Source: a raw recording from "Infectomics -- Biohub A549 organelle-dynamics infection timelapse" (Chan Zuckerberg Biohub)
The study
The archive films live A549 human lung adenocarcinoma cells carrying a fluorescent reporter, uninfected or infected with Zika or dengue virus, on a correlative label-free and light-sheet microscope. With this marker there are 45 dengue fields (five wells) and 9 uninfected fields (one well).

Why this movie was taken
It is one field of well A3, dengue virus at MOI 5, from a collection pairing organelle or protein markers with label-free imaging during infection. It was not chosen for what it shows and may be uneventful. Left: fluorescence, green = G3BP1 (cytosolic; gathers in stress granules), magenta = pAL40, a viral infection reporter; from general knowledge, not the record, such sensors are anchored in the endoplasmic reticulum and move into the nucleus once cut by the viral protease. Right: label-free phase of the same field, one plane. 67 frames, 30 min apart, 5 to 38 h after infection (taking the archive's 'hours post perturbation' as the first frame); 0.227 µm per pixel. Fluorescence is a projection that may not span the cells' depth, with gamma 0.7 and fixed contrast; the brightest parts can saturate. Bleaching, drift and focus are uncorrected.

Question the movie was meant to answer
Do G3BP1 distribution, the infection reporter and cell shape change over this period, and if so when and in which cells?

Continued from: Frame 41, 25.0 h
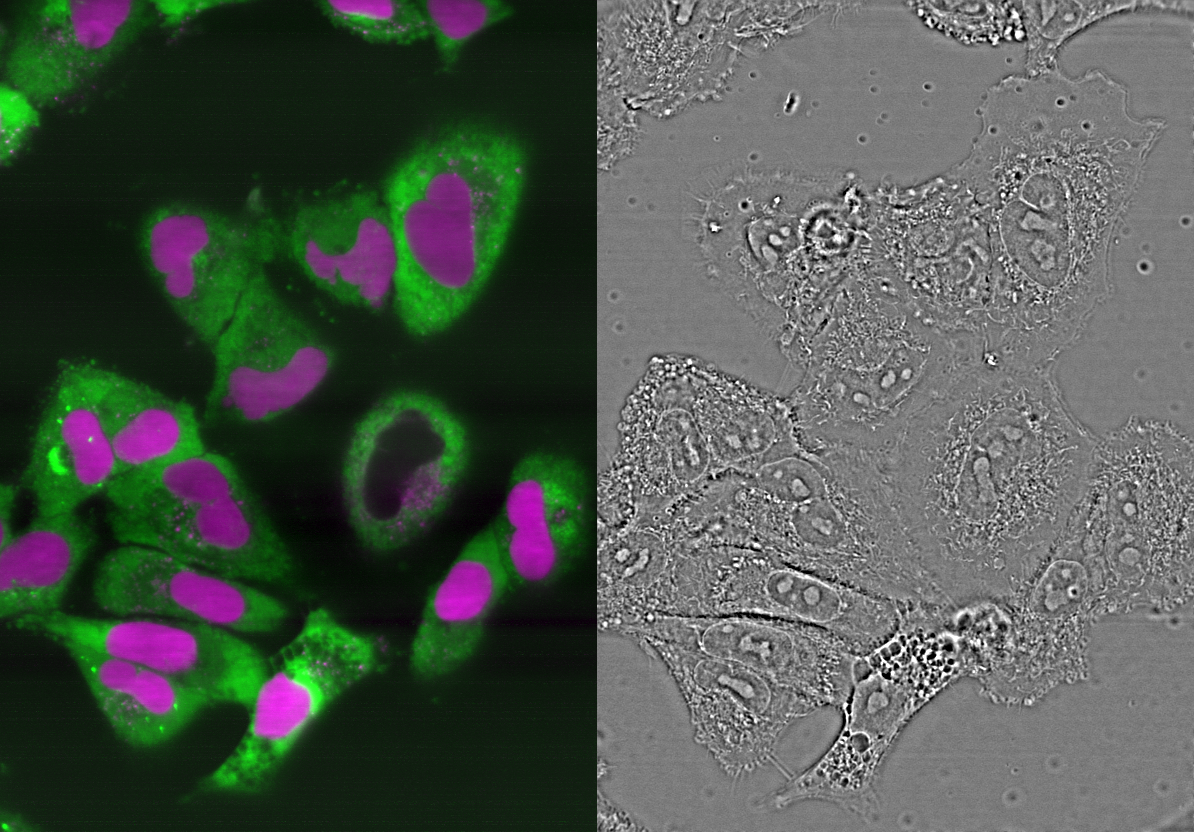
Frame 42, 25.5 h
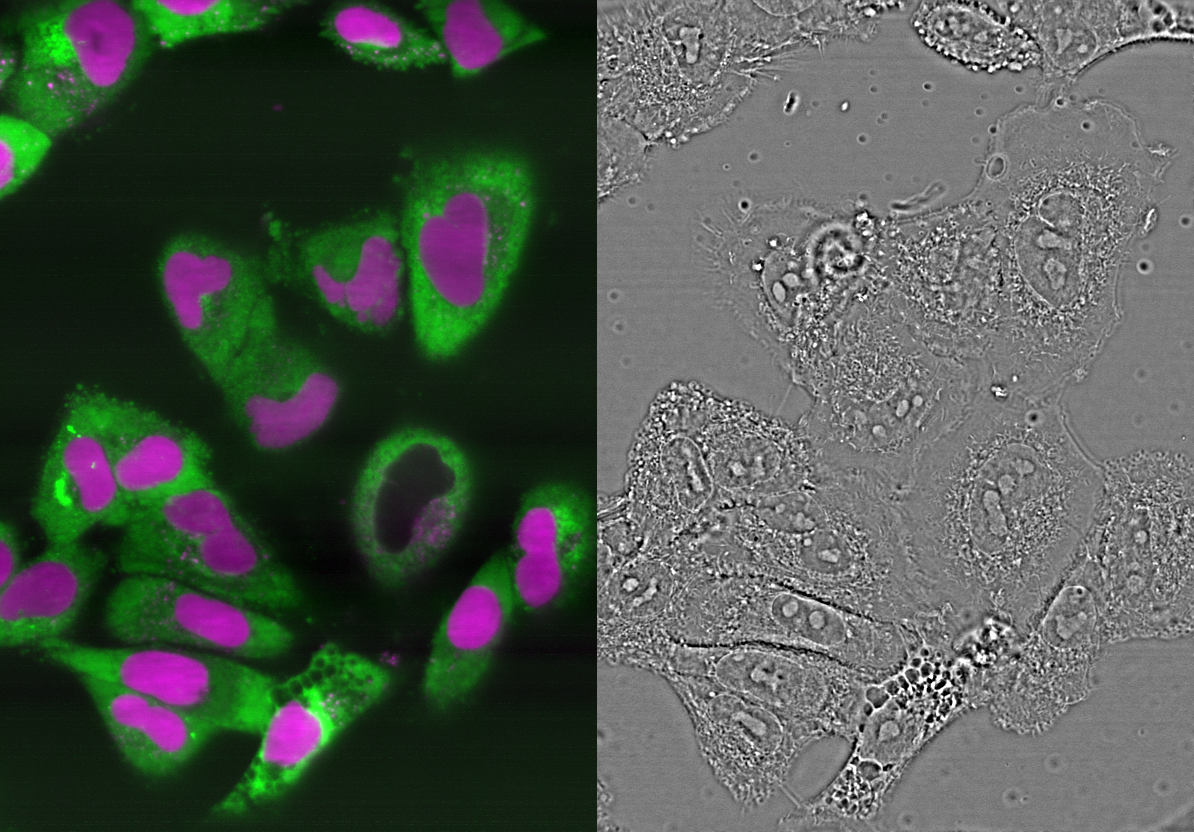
The vacuolating cell is still swelling, and it stays attached with a sharply bounded, pAL40-filled nucleus, so it has not ruptured or lost its nuclear envelope. Vacuoles become more numerous than half an hour ago, by about a third in phase, and several more are large, both in the arm touching its neighbours and at the opposite end, so fusion or fluid uptake continues. G3BP1 outlines them more clearly, to which better focus may contribute. pAL40 puncta lie in the cytoplasm beside the vacuoles and do not visibly line them, which leaves their origin in ER or endosomes open. The adjacent corpse is breaking into smaller granular debris, some of it still carrying pAL40.

The upper left-cluster cell keeps its G3BP1 clump, and its smaller foci now look coarser, perhaps by fusion. In the lowest cell only one focus remains clear, so its assemblies may be dissolving, or have left the imaged depth. The dark lobed-nucleus cell still shows no nuclear reporter, and no cell divides or newly dies.

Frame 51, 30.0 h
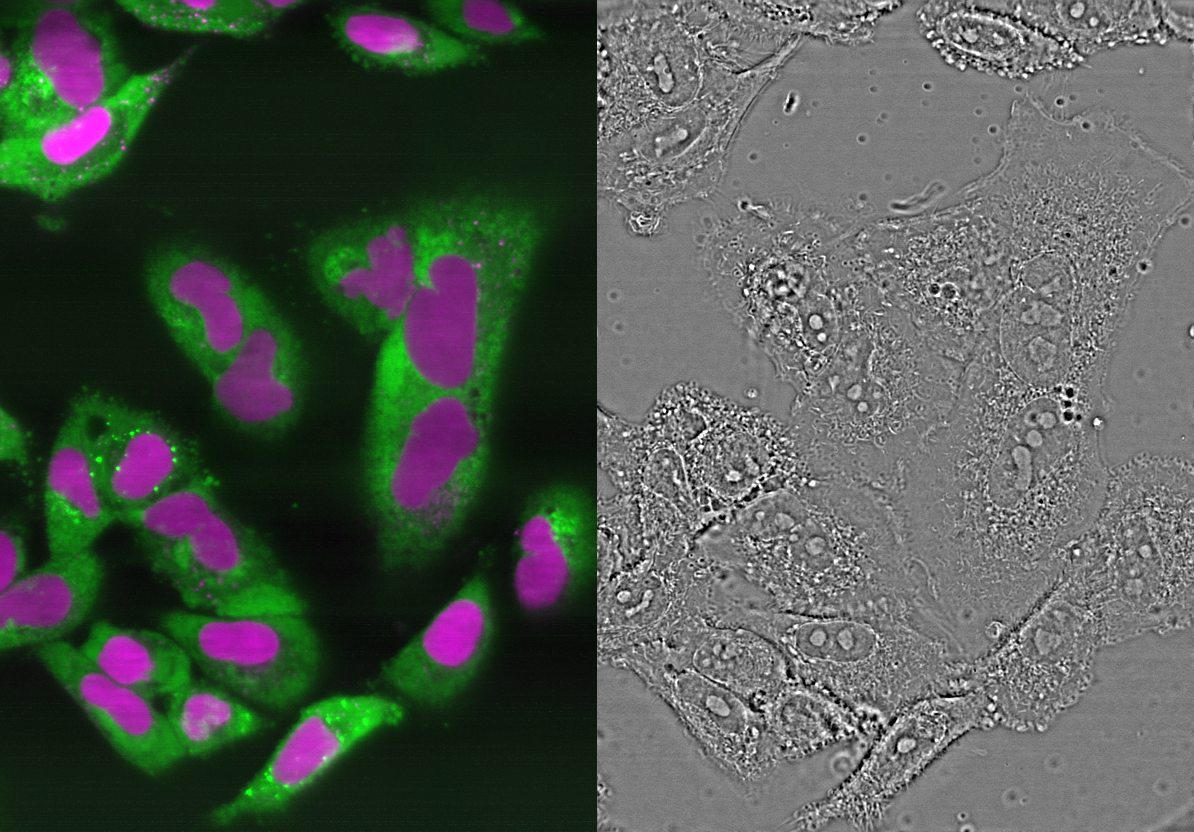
The last pAL40-negative, lobed-nucleus cell has probably fused with its positive upper neighbour. Its nucleus is still nearly dark at 28.5 h, about half filled by 29 h as a faint G3BP1 bridge appears between the two cells, and nearly matches the neighbour's by 30 h, when both nuclei share what looks like one continuous cytoplasm. The neighbour's nuclear signal dips by about a fifth at 29 h before the two converge. Filling this fast, with a loss next door, suggests shared reporter that was already cut; its own late protease with coincidental overlap is less likely.

The right-hand cell of the left cluster's upper pair forms many small, scattered G3BP1 foci between 28 and 28.5 h, which persist to 30 h: the clearest stress granule-like response so far. Its partner's clump disperses.

The vacuolating cell clears its large vacuoles between 26 and 27 h and later shows small G3BP1 foci, so the swelling was reversible. A strongly positive cell beside it retracts by 27.5 h, already dispersing pAL40, is spherical at 28 h and splits by 28.5 h; both daughters have positive nuclei by 30 h, one of them patchy.

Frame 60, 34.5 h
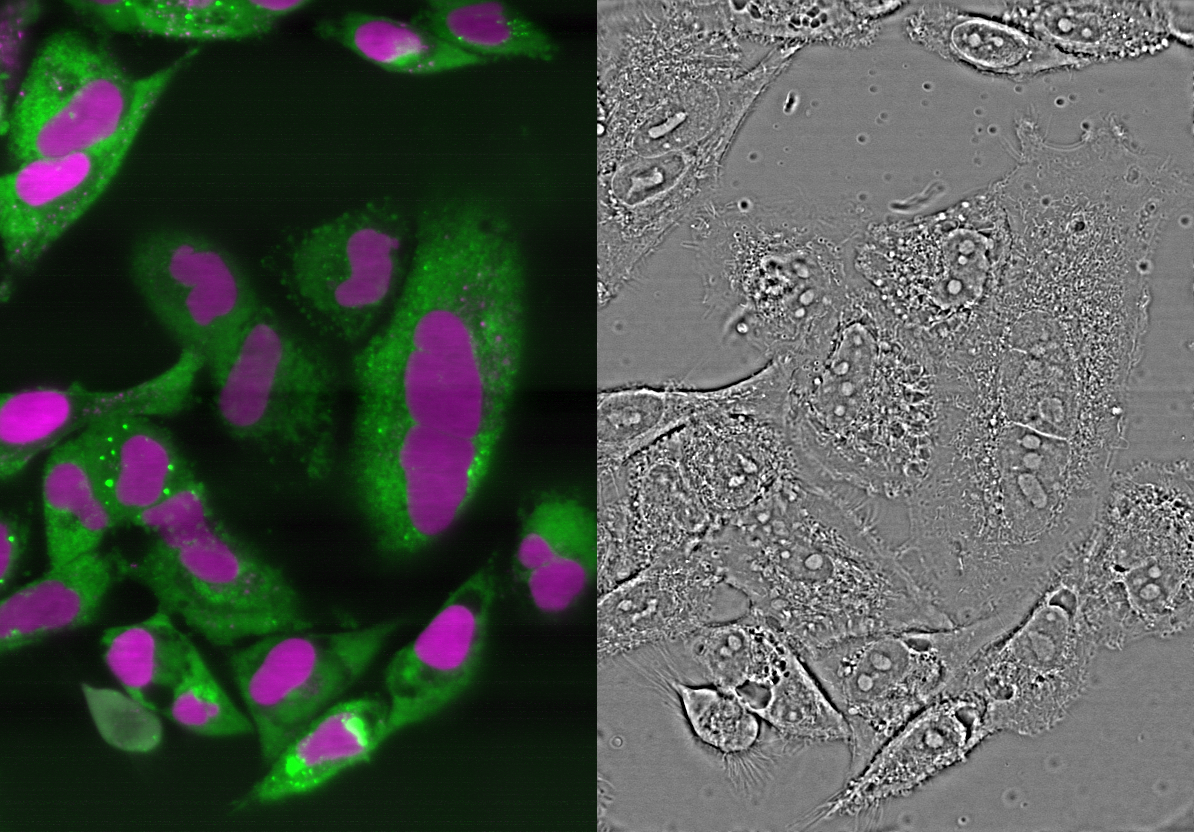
The fused cell makes a stress granule response that rises and falls within this interval. Its G3BP1 is smooth at 32 h, gathers into foci from 32.5 h, peaks at 33–33.5 h, loses about half of them by 34 h and is nearly diffuse at 34.5 h, as if translation stalled and then partly resumed. The right-hand cell of the left cluster's upper pair instead keeps its foci, now fewer and coarser, so granule lifetime differs between infected cells. The fused cell's two nuclei meet by about 31 h and stay together, which supports fusion; in other syncytia, microtubule motors gather nuclei.

A strongly pAL40-positive lower cell dies between 33.5 and 34.5 h, so high reporter does not protect. It shrinks onto retraction fibres without obvious blebbing, then both reporters turn dim and mixed, suggesting leaky membranes and a lytic or late apoptotic death.

The daughter's patchy nucleus becomes one smooth nucleus by 33 h, probably through delayed envelope repair. The formerly vacuolated cell concentrates G3BP1 against its nucleus and regains a few vacuoles from about 31 h, so its recovery is incomplete.

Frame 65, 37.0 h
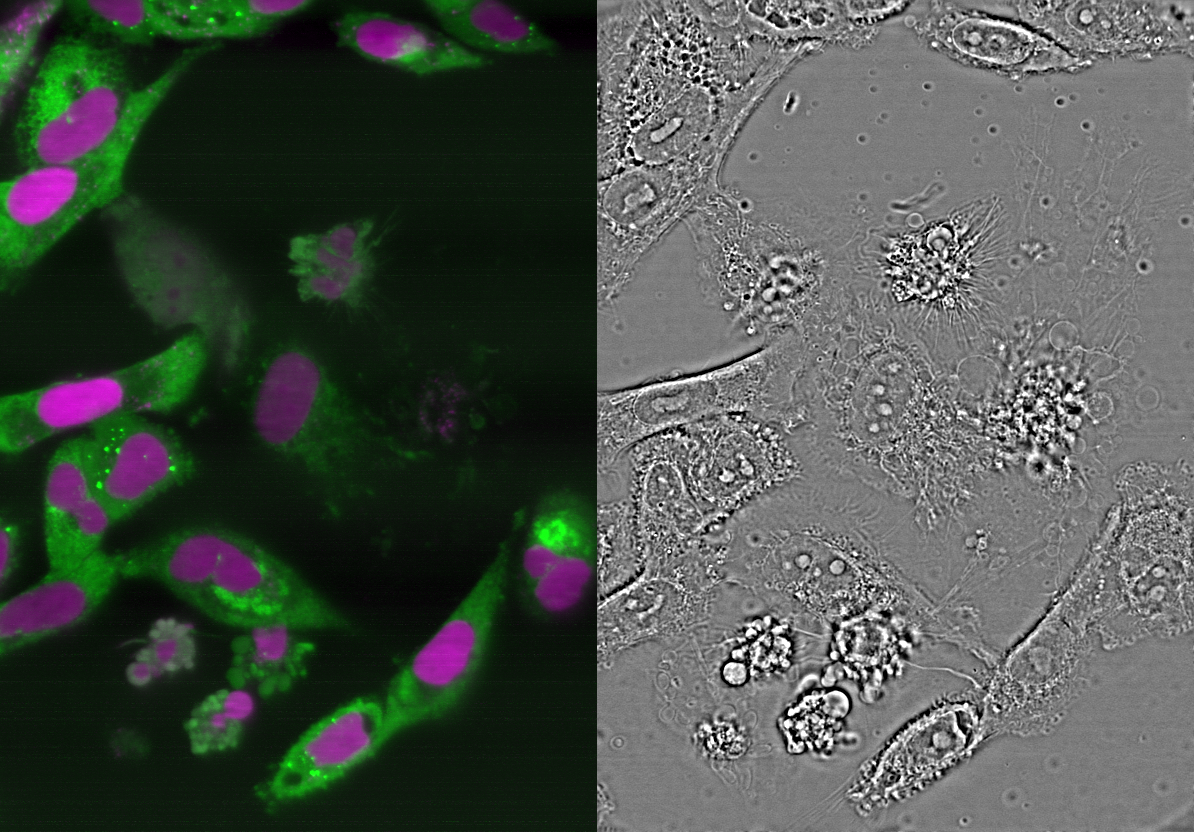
Infected cells now die in a cluster, six within 2.5 h, by at least two routes. In the fused cell, G3BP1 foci return at 35 h, then the whole cell collapses onto retraction fibres by 35.5 h. Its blebs swell, pAL40 no longer marks nuclei, and by 37 h G3BP1 is nearly gone. This fits apoptosis followed by membrane rupture. Two small lower cells, their neighbour and the cell above the fused one also shrink and bleb, the last two only by 37 h. The upper-left cell of the central group instead loses G3BP1 and nuclear pAL40 by 35 h while still spread, suggesting direct lysis.

Granules do not predict death, because the left-cluster cell keeps its foci and survives, while other cells die without clear foci. Accumulated viral damage is a plausible cause. A survivor at the upper-left edge becomes vacuolated by 37 h. The lower binucleate cell, whose upper nucleus looked frayed at 35–35.5 h, has two smooth nuclei again by 37 h, with G3BP1 again gathered beside them in a coarser form.

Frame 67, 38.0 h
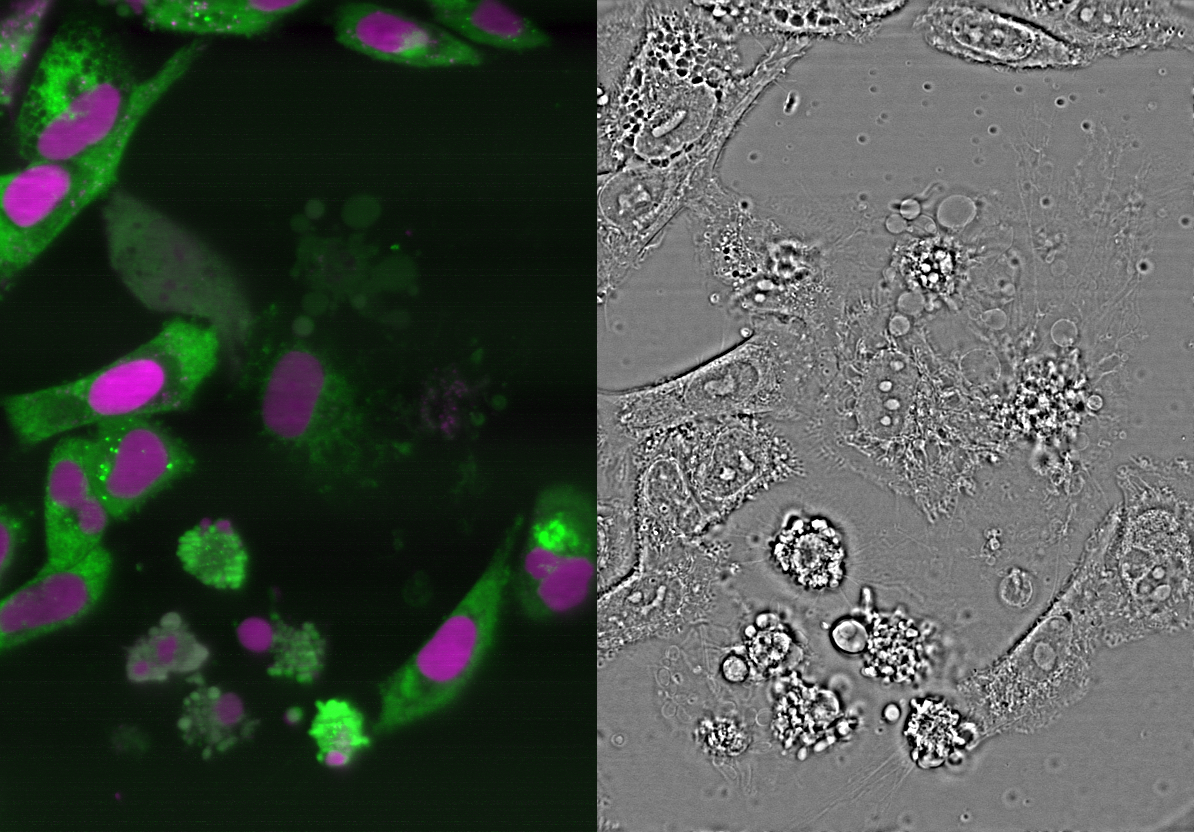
Apoptosis keeps spreading through the infected island and finishes quickly once it starts. By 37.5 h the lower binucleate cell and the bright lower cell that had earlier vacuolated have both gone from spread to tightly blebbing balls. In the binucleate cell pAL40 now marks a few small bodies, as expected if its nuclei condensed and fragmented. Both cells had rearranged G3BP1 beforehand, but the left-cluster cell has kept its foci for nearly ten hours and survives, so condensation alone does not set the time of death.

The cell above the fused one goes further: by 38 h its blebs balloon into pale spheres, and most G3BP1 and its nuclear pAL40 are gone, which suggests membrane rupture after apoptosis. An adjacent lower corpse extrudes a smooth pAL40-filled body, probably nuclear material.

The upper-left survivor's vacuoles coarsen, perhaps by fusion, pressing G3BP1 into a mesh. This need not be immediately fatal: the bright lower cell cleared its first vacuoles and lived about ten hours more before dying here.

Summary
Dengue makes its protease at the ER. Cut pAL40 should then enter the nucleus, while G3BP1 condenses into stress granules if translation stalls. At 5 h, most nuclei are dark and G3BP1 is smooth. Nuclear pAL40 appears in some cells from about 8–9.5 h, close to the roughly 8 h seen with a similar dengue sensor [PMC9640912], and in most by 15.5 h. Two cells lag: one rises from about 17 h and is positive by 21 h, and the other fills only at 29–30 h, probably by fusing with it. Positive cells keep dividing, dispersing pAL40 at mitosis and refilling daughter nuclei within about half an hour. G3BP1 stays mostly smooth until granule-like foci form in a few cells, from 18.5 h and most clearly after 28 h. They fade in some cells but last nearly ten hours in one. Two cells die by about 23.5 h, another by 34.5 h, and many more from 35 to 38 h, mostly by apoptosis-like blebbing, sometimes followed by apparent rupture. Several positive cells survive to the end. Viral damage is the likely cause, though unproven here.

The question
Yes, all three change, but the movie answers only partly. Nuclear pAL40 rises first (dark at 5 h, widespread at 15.5 h, all but one intact cell at 24.5 h). G3BP1 condenses later and in a minority: a left-edge cell (18.5–22 h), left-cluster cells (24.5, 30 and 38 h), the formerly vacuolated cell (30 h) and the fused cell (32.5–35 h). Shape changes through division, migration and vacuolation, then collapse (38 h). Neither reporter brightness nor foci reliably predict death. In two uninfected fields of the same experiment, both from one well, typical nuclear pAL40 stays below the cytoplasmic level and I saw no comparable foci or wave of blebbing deaths; single dengue fields from two other wells show nuclear filling, foci and late deaths like these. That ties the changes to infection, but puncta thin in uninfected cells too, and there is no direct stain for virus or granules, so the cause in any one cell and the foci's identity remain inferred. Thickness and single-plane phase also limit detection of small foci.

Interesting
1. The last dark nucleus fills over about an hour as two cytoplasms join, while the neighbour's nuclear signal dips by about a fifth; the two then match and the nuclei meet. Fusion could spread viral products without new entry. I am fairly confident of fusion, not that dengue causes it. Test with mixed cells carrying different membrane and nuclear labels, with and without virus or protease inhibitor.

2. One cell fills with large vacuoles at 25 h, clears them by 27 h, regains a few from about 31 h and dies by blebbing only at 37.5 h. The first swelling could be reversible ER or endolysosomal expansion rather than a death programme. Reversal is clear; the compartment, and any link to the later death, is unknown. Test with ER and LAMP1 markers, dextran uptake and uninfected controls.

3. Death seems to take different routes: most cells bleb, but one loses G3BP1 and nuclear pAL40 by 35 h and remains as a spread ghost at 38 h. This suggests direct lysis alongside apoptosis; confidence is moderate, since 30-min sampling could miss brief blebbing. Test with faster imaging, a caspase-3 reporter, a membrane-impermeant dye, and caspase or necroptosis inhibitors.

